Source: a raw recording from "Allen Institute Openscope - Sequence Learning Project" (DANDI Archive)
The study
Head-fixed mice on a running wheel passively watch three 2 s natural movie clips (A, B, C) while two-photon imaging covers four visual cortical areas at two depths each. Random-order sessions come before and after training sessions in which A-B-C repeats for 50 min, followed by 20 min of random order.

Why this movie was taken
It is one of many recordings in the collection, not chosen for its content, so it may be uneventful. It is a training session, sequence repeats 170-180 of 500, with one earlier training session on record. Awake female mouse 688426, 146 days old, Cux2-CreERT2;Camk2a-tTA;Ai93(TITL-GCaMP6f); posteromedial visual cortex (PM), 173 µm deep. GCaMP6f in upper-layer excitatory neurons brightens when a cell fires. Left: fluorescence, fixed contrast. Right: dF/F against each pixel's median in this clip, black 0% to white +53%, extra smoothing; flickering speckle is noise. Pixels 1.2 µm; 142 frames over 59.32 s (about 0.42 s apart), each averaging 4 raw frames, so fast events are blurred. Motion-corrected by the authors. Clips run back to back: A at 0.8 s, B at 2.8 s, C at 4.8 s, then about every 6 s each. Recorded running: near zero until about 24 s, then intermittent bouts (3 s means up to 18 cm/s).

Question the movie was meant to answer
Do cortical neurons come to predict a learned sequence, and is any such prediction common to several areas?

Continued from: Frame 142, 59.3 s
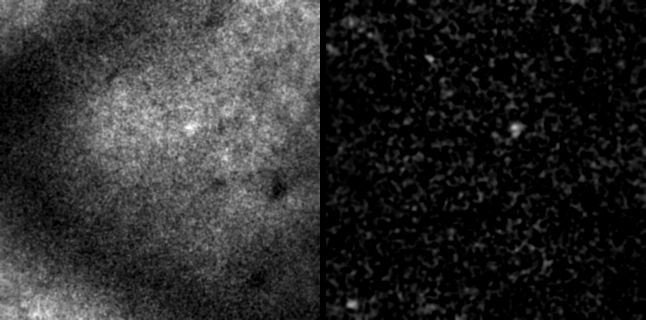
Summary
Upper-layer excitatory neurons in PM fire sparsely, and GCaMP6f reports the calcium that enters as they spike. Each cell is usually bright for only a sample or two, but many of the same cells return at the same point in the 6 s cycle. An early-B neuron fires clearly on eight of ten B passes, followed on several by a mid-B neuron. A has opening, mid and late cells that respond on some passes and fail on others. C has the largest group, with a partly conserved order ending in a cell beside the vessel shadow.

The late-C group appears at 0.4 s, nearly vanishes on the next three passes, is weak at 24.4 s, then returns at about 30, 36, 42, 48 and 54 s. Most cells fade around the switch to A. Running began after 24 s and accompanied or just preceded the responses at 30, 36 and 48 s, but those at 0.4, 42 and 54 s came with recorded running near zero. C's content therefore probably selects the cells, while running, arousal or slow drift may set how many join. Slight axial motion may exaggerate some steep changes; no lateral shift is evident.

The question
This movie alone does not answer whether neurons learn to predict the sequence, because a fixed order confounds late-clip tuning with anticipation. Cells did fire just before or across switches (30.7, 44.6, 47.1 and 58.9 s). A random-order recording of nearly the same field in this mouse, five days earlier and before training, helps. Cells at matching positions fired late in C before grey and before A, late in A before B, C or grey, and around the end of B whatever followed. For these cells, tuning to the current clip or its ending is the better explanation, and no learning is needed. The match is by position across planes 12 µm apart, so identity is probable, not certain. Near silence around other switches (12.6, 50.5, 52.6 and 56.4 s) argues against a reliable, population-wide signal in this plane, but not against a weak or rare one. A full test needs random-order sessions after training as well. One area at one depth cannot show whether prediction is shared.

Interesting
1. Time within the clips is written in which neurons are active. Activity patterns one full cycle apart resemble each other more than patterns at intermediate delays, weakly even before running began, and the random-order recording lacks this peak. Confidence is high for the recurrence, low for any claim of an internal clock. Playing clips at altered speed or with shuffled frames would separate scene content from elapsed time.

2. Running may add cells to the C response rather than create it. A core returned with the mouse still, while at least three others fired clearly only on the two passes with running during late C (about 30 and 48 s). Confidence is low with two passes, and a PM survey found activity falling with running more often than rising (PMC8967903). Comparing many still and running repeats, with pupil size and a structural marker for axial motion, would test it.

3. One neuron fires around the end of B, often carrying past the switch into C (29.0, 34.9, 47.1 and 58.9 s). It could be tuned to B's last frames or to their disappearance. Confidence is moderate that it is not specific to C. Cutting B short, or holding its last frame, would distinguish these.

